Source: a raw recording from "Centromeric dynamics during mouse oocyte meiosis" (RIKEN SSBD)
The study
A collection of confocal time-lapses of mouse oocytes in meiosis, on SUMO, PIAS ligases, Sgo2 and PP2A at centromeres, and on centromeric cohesion.

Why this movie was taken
It is one of several recordings of oocytes expressing mEGFP-Rec8f-mCherry-CENP-C, a fusion placed at kinetochores whose two tags are joined by what is, by its name, a cleavable Rec8 fragment. Companion movies use a version named non-cleavable (nc). Left panel: fluorescence, maximum projection of 5 planes 3.9 µm apart; green is mEGFP and magenta mCherry, probably both on the fusion (the archive's colour key seems copied from another set), so overlap looks white. Right panel: transmitted light, middle plane only. 0.138 µm per pixel, 35 µm field; 270 frames about 2.01 min apart, 0 to 539.9 min. The meiotic stage at the first frame is not recorded, and no treatment is stated. Whole-field jumps are probably microscope re-centring. Images are smoothed, gamma 0.8, with fixed contrast per channel; bleaching is uncorrected, and the sparse planes may miss or overlay spots.
Question the movie was meant to answer (inferred from the construct): do the green and magenta signals at kinetochores change relative to each other during meiosis, and if so, when and where?

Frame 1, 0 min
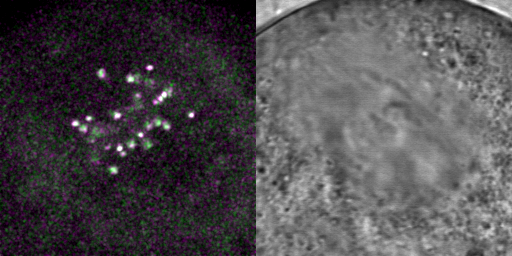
The oocyte is in meiosis I, probably late prometaphase or metaphase. No nuclear envelope is visible, and a smooth, faintly fibrous zone that excludes granular organelles lies near the cortex, as expected of a spindle.

A mouse oocyte carries 20 bivalents, each a pair of homologues linked by crossovers and by Rec8 cohesin along the arms. Sister kinetochores act together, so the two homologues can be pulled toward opposite poles. In other work, separase cleaves arm Rec8 once the APC/C destroys securin and cyclin B1, and homologues part. Sgo2–PP2A keeps pericentromeric Rec8 dephosphorylated and resistant, so sisters stay joined until meiosis II.

The fusion probably reports this protease activity at kinetochores: CENP-C should hold mCherry in place, while cutting the Rec8 fragment would free mEGFP to diffuse away. A selective mEGFP loss would indicate cleavage; bleaching or kinetochore loss must be excluded.

Now most of the roughly 25–30 resolved kinetochore foci carry both tags, so the fusion appears largely intact, with little sign of separase activity. Small differences between foci are within what noise could produce. The foci spread over about 15 µm in loose, roughly parallel rows, suggesting bivalents under tension but not tightly aligned; the projection leaves this uncertain.

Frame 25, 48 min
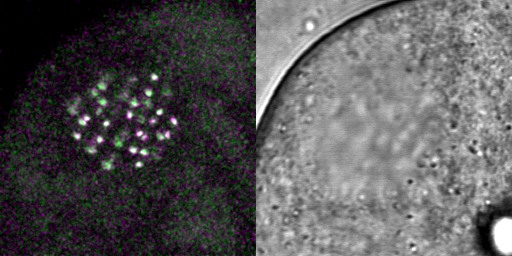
The kinetochores remain in a single cluster, so the oocyte is still in meiosis I with no sign of homologue separation. The arrangement has changed, though. The slanted band, which lay roughly across the fibres of the clear zone at the start, opens from about 16 min into a rounder field by 24–32 min, and is now a disc about 13–15 µm across with fairly even spacing. Over the same period the clear zone loses its long fibres and becomes rounder. The simplest reading is that the spindle has tilted toward the viewer, so a plate first seen nearly edge-on is now seen closer to face-on. The shifting cortex and the refractile droplet entering the field make rolling of the whole oocyte a possible cause; spindle rotation or real spreading of bivalents could also contribute.

Most of the roughly 30 or more foci still carry both mEGFP and mCherry. Without a sustained, selective mEGFP loss, there is no evidence yet that separase is active.

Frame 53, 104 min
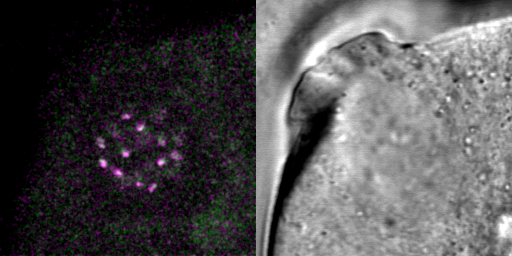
The oocyte has very probably entered anaphase I, with separase becoming active at about 100 min. Until 98 min the kinetochores stay in the same disc of some 30 foci carrying both tags equally. At 100 min mEGFP begins to fall behind, and by 104 min the foci have lost about half of it while keeping most of their mCherry. Such a rapid, selective loss fits cleavage of the Rec8 fragment, with mEGFP diffusing away while CENP-C holds mCherry; bleaching should be gradual, and kinetochore loss would remove both tags. In a companion oocyte with the non-cleavable fusion, the tag balance does not change as homologues part.

As mEGFP falls, the kinetochore field stretches, from roughly 13–16 µm long to about 19 µm at 102 min, with foci drawing toward two ends. This is probably the start of homologue separation, seen obliquely. By 104 min only about 12–18 foci remain, in a loose ring about 10 µm across, so one homologue set is left in view and its partner has passed out of the imaged planes or field. Beside the clear zone, the cortex that was smooth at 102 min is now bulged and folded inward, probably beginning first polar body extrusion; the view also jumps here, so part of this change may be a new optical plane.

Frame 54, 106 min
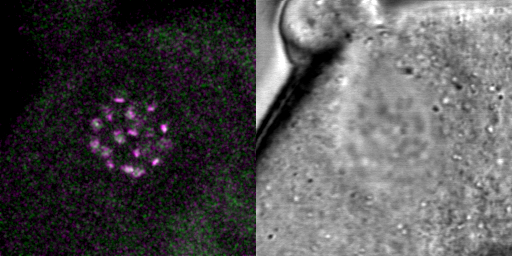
The oocyte is probably still in anaphase I. One homologue set appears to lie face-on in a disc about 10–11 µm across, with dark chromosome clumps in the clear zone matching the kinetochore positions. About 15–18 foci are now resolved, near the 20 expected if each dyad's fused sister kinetochores make one focus. Their reappearance probably reflects a focus shift, since the whole field jumped, rather than new kinetochores.

mCherry still dominates, but several foci look nearly white, and overall the kinetochores keep roughly half of their earlier mEGFP. Cleavage is therefore incomplete so far or uneven between kinetochores, though noise or a different imaged depth could add to the mixture.

At the cortex, the broad bulge now appears as a rounded lobe with a sharp crease at its base. Furrow constriction during polar body extrusion would do this, but a new optical plane could too. No chromosomes are visible inside the lobe.

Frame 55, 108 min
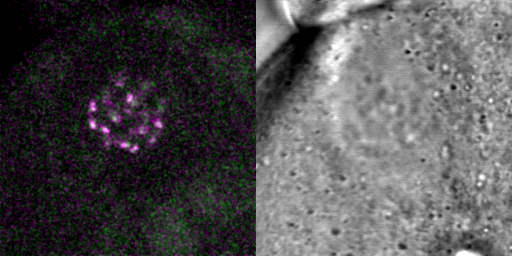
The oocyte is probably still in anaphase I, and the loss of mEGFP is holding. mCherry dominates the bright kinetochores for a third consecutive frame, and only some foci, mostly dimmer ones inside the disc, keep a whitish or mEGFP tint. That persistence favours separase cleavage of the Rec8 fragment over a momentary dip in signal, with some uncut fusion or noise explaining the rest.

The kinetochore set stays about 10–11 µm across with roughly 15–18 resolvable foci, and dark chromosome clumps still match it in the clear zone. The dyads are therefore not visibly spreading or collapsing sideways. Several of the brightest foci now line one side of the rim, which could reflect a slight tilt of the set or a new imaged depth. Movement toward a pole along the viewing axis would be hard to see.

The cortical lobe has mostly left the field and the cortex beside it is blurred, so a changed plane prevents judging whether the furrow advanced. The partner homologue set remains unseen.

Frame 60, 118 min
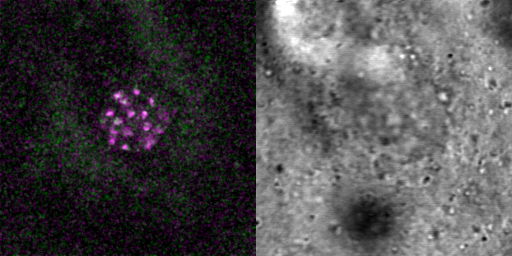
The oocyte appears to be progressing through anaphase I, with the visible homologue set drawing modestly together. Its kinetochores occupy a disc about 10–10.5 µm across at 108–110 min and roughly 9 µm by 116–118 min, a gradual contraction that persists. Dyads converging toward a spindle pole would do this, though a tilted set could also look smaller. About 18–20 foci are now resolved, strengthening the view that this is one complete set of 20 dyads.

mCherry stays bright while whitish foci, still present at 112–114 min, become scarcer by 118 min. Remaining Rec8 fragment is probably still being cleaved, although faint mEGFP is hard to separate from noise.

The clear zone and its chromosome clumps give way to granular cytoplasm while the kinetochores remain in the imaged stack. The optical plane has clearly changed, perhaps because the microscope followed this set along the viewing axis. Furrow progress and the partner set therefore cannot be judged.

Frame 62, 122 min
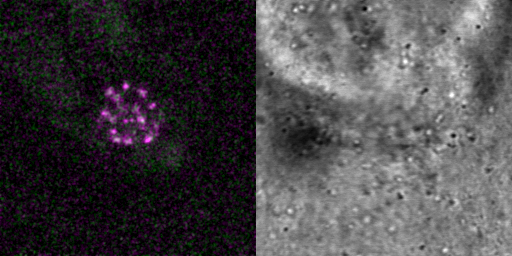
The oocyte is probably still in anaphase I or near telophase I, with the visible homologue set packing slightly tighter. Its kinetochores span roughly 9 µm at 118 min and just over 8 µm by 122 min. This continues the earlier contraction and fits dyads converging near a pole, although tilt could contribute and each step is close to measurement error. About 15–20 foci remain scattered separately, so no dyads are visibly lost or merged into one mass. The dimmer, blurrier foci at 120 min are sharp again at 122 min, so that change was probably focus or movement.

The loss of mEGFP appears to have levelled off. mEGFP now makes up about a third or less of the tag signal, against half before anaphase, and it neither falls further nor recovers between 118 and 122 min. The fusion at these kinetochores is probably largely cut, and the few whitish foci at 122 min lie within frame-to-frame scatter.

A rounded border is now clearer beside the set. It could be the extruding polar body, but the changing optical plane leaves furrow progress unresolved, and the partner set is not identifiable.

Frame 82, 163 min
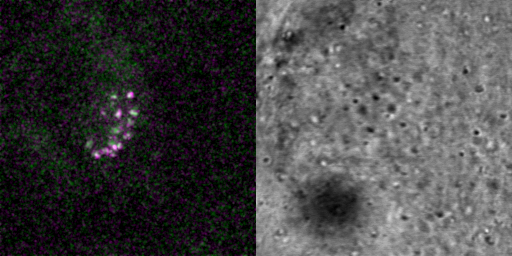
The oocyte has probably left telophase I and begun organising a meiosis II spindle, while separase activity has probably fallen. The dyads remain in a compact, flattened set about 8 µm long at 128–136 min. From 143 min they form a looser, elongated arrangement, and by 163 min a curved band about 10 µm long and roughly 5 µm wide. A second spindle could be rearranging the dyads, but a disc turning toward edge-on would look similar. About 15–18 foci are resolved, and overlap hides whether sister kinetochores have become separate.

mCherry still dominates through 136–143 min. Whitish foci become more evident from 149 min, and by 163 min many carry clear mEGFP, some strongly. Newly made, uncut fusion loading onto kinetochores would explain this, since diffused mEGFP should not rebind. Loss of mCherry signal or a focus change could exaggerate the shift. The rounded lobe has left the view, so polar body completion cannot be judged.

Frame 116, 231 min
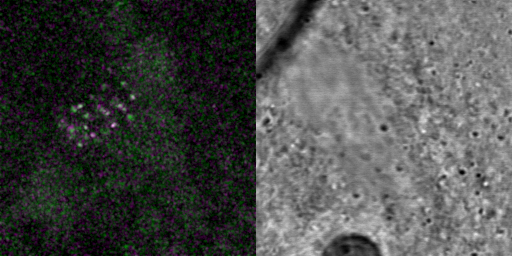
The oocyte has probably passed through prometaphase II, and its dyads are now gathering on a meiosis II spindle. They are still a narrow group about 10 µm long at 175 min, then scatter to roughly 15 µm across by 197 min and draw back into a band about 10 by 6–8 µm by 219–231 min. Meanwhile the organelle-free zone lengthens away from the cortex and looks faintly fibrous at 209 min. The band now lies across it, as expected if microtubules first spread the dyads and then balanced poleward pulls on sister kinetochores. This scattering supports real rearrangement over the simple turning I allowed at 163 min, although tilt may contribute.

At 219 min roughly 20–25 foci are resolved, some in close pairs, so a few sister kinetochores may now appear separately, but noise limits the count. From about 180 min the foci carry mEGFP and mCherry about equally, the balance they had before anaphase I, though each focus is only about half as bright as then. This fits uncut fusion replacing cut fusion while separase is inactive. Both tags grow fainter between about 165 and 185 min, mCherry rather more, so part of the return to balance is loss of old mCherry. In the non-cleavable companion both tags also fade together at this stage, so the dimming is not peculiar to cut fusion. No sister segregation is visible.

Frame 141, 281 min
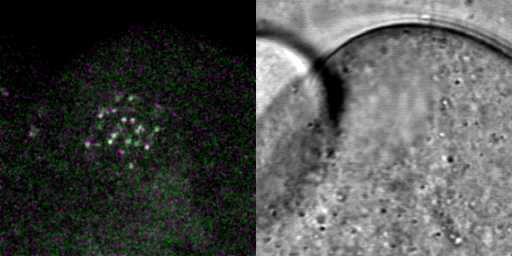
The oocyte has probably reached metaphase II and is holding there. From 239 to 265 min the dyads keep a band about 8–10 µm across, and by 257 min this lies across the middle of a lens-shaped, fibrous clear zone, as expected when opposed pulls on sister kinetochores balance at the equator. By 273–281 min the band opens into a rounder field about 10 µm across while the clear zone shortens and loses its fibres. Spindle tilt explains both better than sister separation, since the foci do not split into two groups.

Most foci still carry both tags, so separase is probably inactive; in other work, Emi2 restrains the APC/C during this arrest. A strongly mEGFP-bearing focus lies apart at 273 min, perhaps a poorly aligned dyad, but I cannot follow it to 281 min.

Distinct cell borders separate the oocyte from a granular neighbour, outlined from about 239 min and clearer as the view shifts; it is probably the completed first polar body. From 273 min one to a few foci appear inside it, about 12–18 µm from the oocyte's own set, and carry both tags. They probably belong to the missing partner set.

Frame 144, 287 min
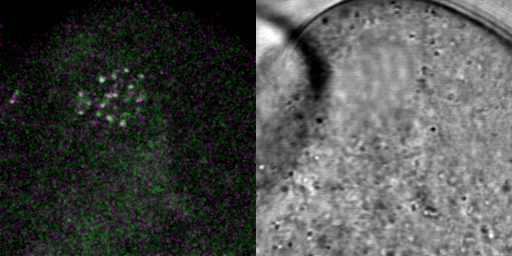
The oocyte appears to hold its metaphase II arrest, with no sign of sister separation. The dyads stay in one rounded field about 9–10 µm across, with roughly 20–25 resolved foci. The foci rearrange between frames without sorting into two groups, so the changes probably come from small spindle tilts, chromosome jostling and the shifting focus. Most foci still carry both tags, with no sustained loss of mEGFP, so the fusion remains largely uncut and separase is probably inactive.

The clear zone remains rounded and blotchy, and at 287 min short parallel streaks cross it. These could be chromosome arms or spindle fibres, and cannot be told apart here.

One or two foci recur inside the granular neighbour in every frame, about 11–14 µm from the oocyte's own set. That persistence strengthens the view that this is the first polar body and that it holds some of the missing homologue set; most of that set is probably outside the field or the imaged planes. These foci carry both mEGFP and mCherry, so the polar body's kinetochores probably also hold uncut fusion again, though too few are seen to measure the balance.

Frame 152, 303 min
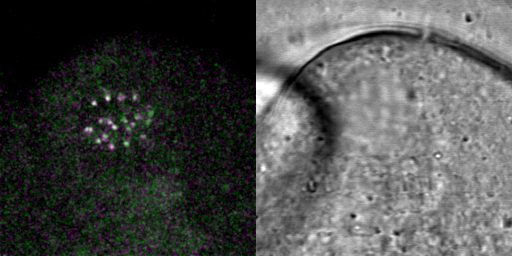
The oocyte is still holding its metaphase II arrest. The dyads keep to a single field about 9 by 7.5 µm, with roughly 20–25 resolved foci. At 293–295 min these foci fall into two or three loose rows, which blur together at 297–301 min. By 303 min a row of about four lies some 2–3 µm from the rest. Sister separation should instead produce two comparable groups moving steadily apart, so slight spindle tilt and chromosome jostling probably explain the rows. The clear zone stays rounded and blotchy around the set, as expected of a spindle seen obliquely or near end-on.

Most kinetochores still carry both tags, and individual foci shift tint in either direction between frames. The fusion therefore remains largely uncut, and separase is probably inactive.

The foci in the probable first polar body move to the edge of the field at 289 min and are not clearly recovered by 303 min. This set has probably drifted out of the field or the imaged planes, so its tags cannot be followed.

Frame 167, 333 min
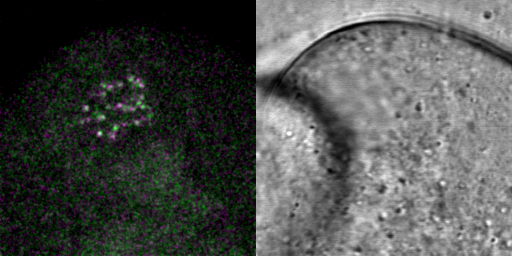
The oocyte is still arrested in metaphase II, with its dyads in one field and no anaphase under way. Kinetochores occupy about 9–9.5 µm by 8–9 µm throughout, roughly the extent seen before. They are spaced quite evenly at 313–317 min, with about 20–25 resolved foci, then regroup into an irregular, partly open arrangement by 333 min. The row that stood apart at 303 min does not keep moving away, which supports jostling or spindle tilt rather than sister segregation. A few foci look elongated or closely paired, perhaps sister kinetochores, but overlap prevents certainty.

Most kinetochores keep both tags, and the mix of tints fluctuates without a sustained loss of mEGFP. Separase therefore probably remains inactive, its restraint now lasting well over an hour since the plate formed.

The spindle's organelle-free zone stays beside the boundary with the probable first polar body, but its blotches become fainter by 333 min, perhaps because the optical plane changed. No second furrow is visible, and the partner set remains unidentified.

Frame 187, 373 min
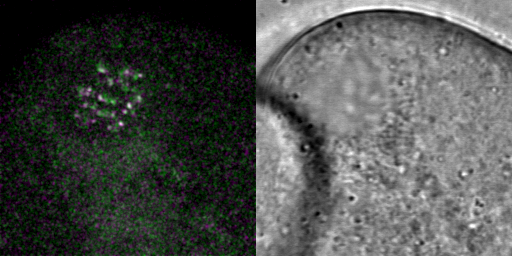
The oocyte is still holding its metaphase II arrest. The dyads remain in one field about 9 µm across, with roughly 25 resolved foci. One focus lies slightly outside the set at 347 min but is not apart by 353 min. The set then looks more open in the middle at 359 min and fills in again by 367 min. These reversible shifts fit kinetochores jostling under balanced microtubule pull in a spindle seen obliquely or near end-on, whereas sister separation would keep going in one direction.

Most kinetochores still carry mEGFP, many with mCherry too, so the fusion is probably still uncut and separase restrained. Several foci are mEGFP-rich and drawn out into short streaks at 373 min. These could be neighbouring sister kinetochores, or movement and overlap, and one frame cannot decide.

The spindle's organelle-free zone becomes better outlined by 359–373 min and its blotches return within the kinetochore field. That supports a focus change, not chromosome loss, as the cause of their fading at 333 min. No second furrow is visible.

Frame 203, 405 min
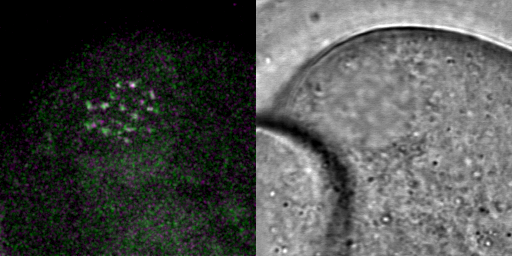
The oocyte is still holding its metaphase II arrest, and nothing progresses towards anaphase. The dyads stay in one field about 9–10 by 8 µm, with roughly 20–25 resolved foci. These foci loosen and regroup, forming a small ring on one side at 399 min that has opened by 405 min. Such reversible changes fit chromosomes jostling under balanced pulls, with slight spindle tilt. The drawn-out streaks at 373 min mostly give way to separate points by 379 min, so they were probably overlap or movement. A few paired or elongated foci at 405 min could be sister kinetochores, but projection prevents certainty.

Individual kinetochores differ in tint from frame to frame, but the set as a whole keeps mEGFP and mCherry in equal balance from 373 to 405 min. No cleavage is under way, so the fusion is probably still largely uncut and separase restrained.

The spindle's rounded, blotchy clear zone persists, consistent with an oblique or near end-on view. A faint haze near the polar body boundary at 405 min may belong to the partner set, but one frame cannot establish this.

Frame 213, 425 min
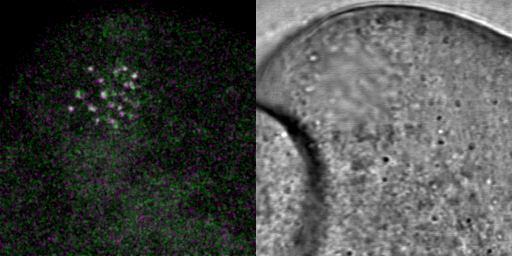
The oocyte is still holding its metaphase II arrest, its dyads in one field about 9 by 8 µm with roughly 20–25 resolved foci. At 409–411 min a few kinetochores lie toward the polar body side. By 415 min about five or six form a small cluster there, set apart by a gap, but the gap is less distinct at 419–421 min and only a few scattered foci remain on that side at 425 min. Sister separation would make two comparable groups that keep parting, so jostling or slight spindle tilt is more likely.

mCherry is slightly ahead at 419 min, but the tags are level again by 421 min. So brief a dip again argues against cleavage, so separase is probably still restrained.

The spindle's clear zone changes from blotchy to finely streaked at 425 min, perhaps spindle fibres or chromosome arms brought into view by a small tilt or focus change. At 415–417 min a few faint foci carrying both tags appear inside the polar body, about 20–25 µm from the oocyte's set. They probably belong to the partner set, but they leave the view again by 419 min.

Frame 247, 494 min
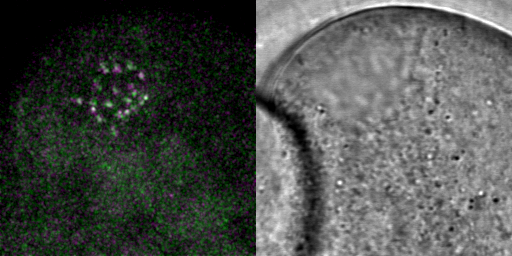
The oocyte is still holding its metaphase II arrest, now more than 200 min after the plate formed. The dyads stay in one field about 8–10 µm across, with roughly 20–25 resolved foci. Some line up in a curved row at 472 min, and by 482–494 min most outline a loose ring with a few foci inside. A plate seen nearly face-on, with many kinetochores toward its rim, would look like this. One focus lies about 2 µm outside the ring at 494 min, too little to suggest sister segregation.

Tints still vary between kinetochores, but the two tags stay balanced overall, so the fusion is probably largely uncut and separase restrained. The spindle's blotchy clear zone persists under the cortex, and no second furrow appears.

A focus recurs within the probable first polar body between 446 and 460 min, about 15–18 µm from the oocyte's set, and then leaves the view. It carries both mEGFP and mCherry each time, and most mEGFP at 456 min. It probably belongs to the partner set, whose kinetochores therefore seem to hold uncut fusion too.

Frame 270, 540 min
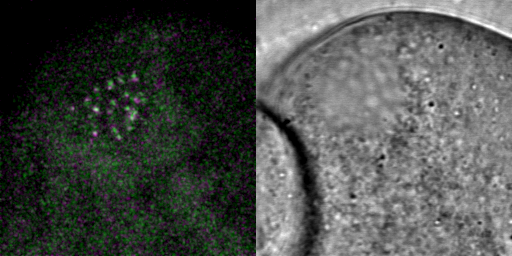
The oocyte is still in metaphase II arrest when the recording ends, about 270 min after the plate formed. The dyads stay in one field about 8–9.5 µm across with roughly 20–25 resolved foci. The ring seen at 494 min opens, fills in and loosens again, as expected of chromosomes jostling in a plate seen obliquely or nearly face-on. One focus recurs about 2 µm outside the set on the polar body side in most frames. It moves no farther away, so it may be a slightly misaligned dyad, but it is not segregating. The spindle's clear zone keeps its blotches, probably chromosomes, and no second furrow forms.

Most kinetochores still carry mEGFP at 540 min, and several are mEGFP-rich, so separase probably remains restrained.

Across the movie, mEGFP is selectively lost only once. The loss begins at about 100 min, as the oocyte enters anaphase I, and deepens until about 118 min. The balance then recovers gradually and is level again by about 180–200 min, which fits newly made, uncut fusion taking the place of cut fusion. The dimming of both tags and the rarely seen partner set limit any measure of how complete cleavage was.

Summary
Meiosis I parts homologues when separase cuts arm Rec8; in other work, Sgo2–PP2A keeps sisters joined by protecting pericentromeric Rec8. Here the oocyte starts in late prometaphase or metaphase I, its kinetochores carrying mEGFP and mCherry equally through 98 min. From 100 min mEGFP falls while mCherry holds, so separase has probably become active, and at 102 min the kinetochore field stretches to about 19 µm as homologues begin to part. One set of roughly 15–20 foci then stays in view, narrowing from about 10.5 to 8 µm by 122 min, as if converging toward a pole. The partner set leaves the view, but a probable first polar body is outlined from about 239 min, and a few foci appear inside it at 273–289 min and again near 415 and 446–460 min. From 143 min the dyads loosen as mEGFP gradually returns. They scatter to about 15 µm by 197 min, then gather on a probable meiosis II spindle. From about 265 min to 540 min they jostle in one field without separating, as expected of metaphase II arrest, when separase should be restrained.

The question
Yes for when, partly for where. The two tags are balanced until 98 min. mEGFP then drops to roughly a third of the tag signal between 100 and 118 min, around the probable anaphase I onset, with mCherry first unchanged. The balance recovers slowly, becoming level at about 180–200 min, and stays level to 540 min. Companion oocytes support cleavage of the Rec8 fragment as the cause: one with the same cleavable fusion shows the same fall and recovery around its own anaphase I, one with the non-cleavable fusion segregates with no change in balance, and one that never leaves meiosis I keeps its balance for 540 min, so bleaching is not enough. Completeness and differences between kinetochores remain unresolved because of noise, sparse planes and clipped bright foci. The polar body kinetochores that come into view later carry both tags, but the partner set cannot be followed through anaphase.

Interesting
1. Kinetochores regain much of the lost mEGFP balance within about an hour. mEGFP first brightens, then both tags dim and mCherry dims more, so old, cut fusion is probably being replaced by new or uncut cytoplasmic fusion. The recovery is certain, since a second oocyte repeats it; its cause is not. Cycloheximide and FRAP would test synthesis against exchange.

2. The sensor is cut at kinetochores as anaphase I begins, yet sisters stay together to the end. In other work, Rec8 at the core centromere is itself cut in meiosis I, but Sgo2 delays this until late telophase, and only pericentromeric Rec8 survives to metaphase II (PMC8629431). A fragment carried on CENP-C may escape even that delay, perhaps because protection is local or the fragment lacks what Sgo2–PP2A acts on. This is moderately likely. Tethering PP2A to the sensor, depleting Sgo2 and placing the fragment at pericentromeric chromatin would test it.

3. The dyads scatter and regroup over roughly 143–231 min, rather than passing directly from one plate to the next. Meiosis II microtubules may spread them before correcting attachments. I am moderately confident, since tilt contributes. Dense z-stacks with labelled tubulin, with and without Aurora kinase inhibition, would separate these.

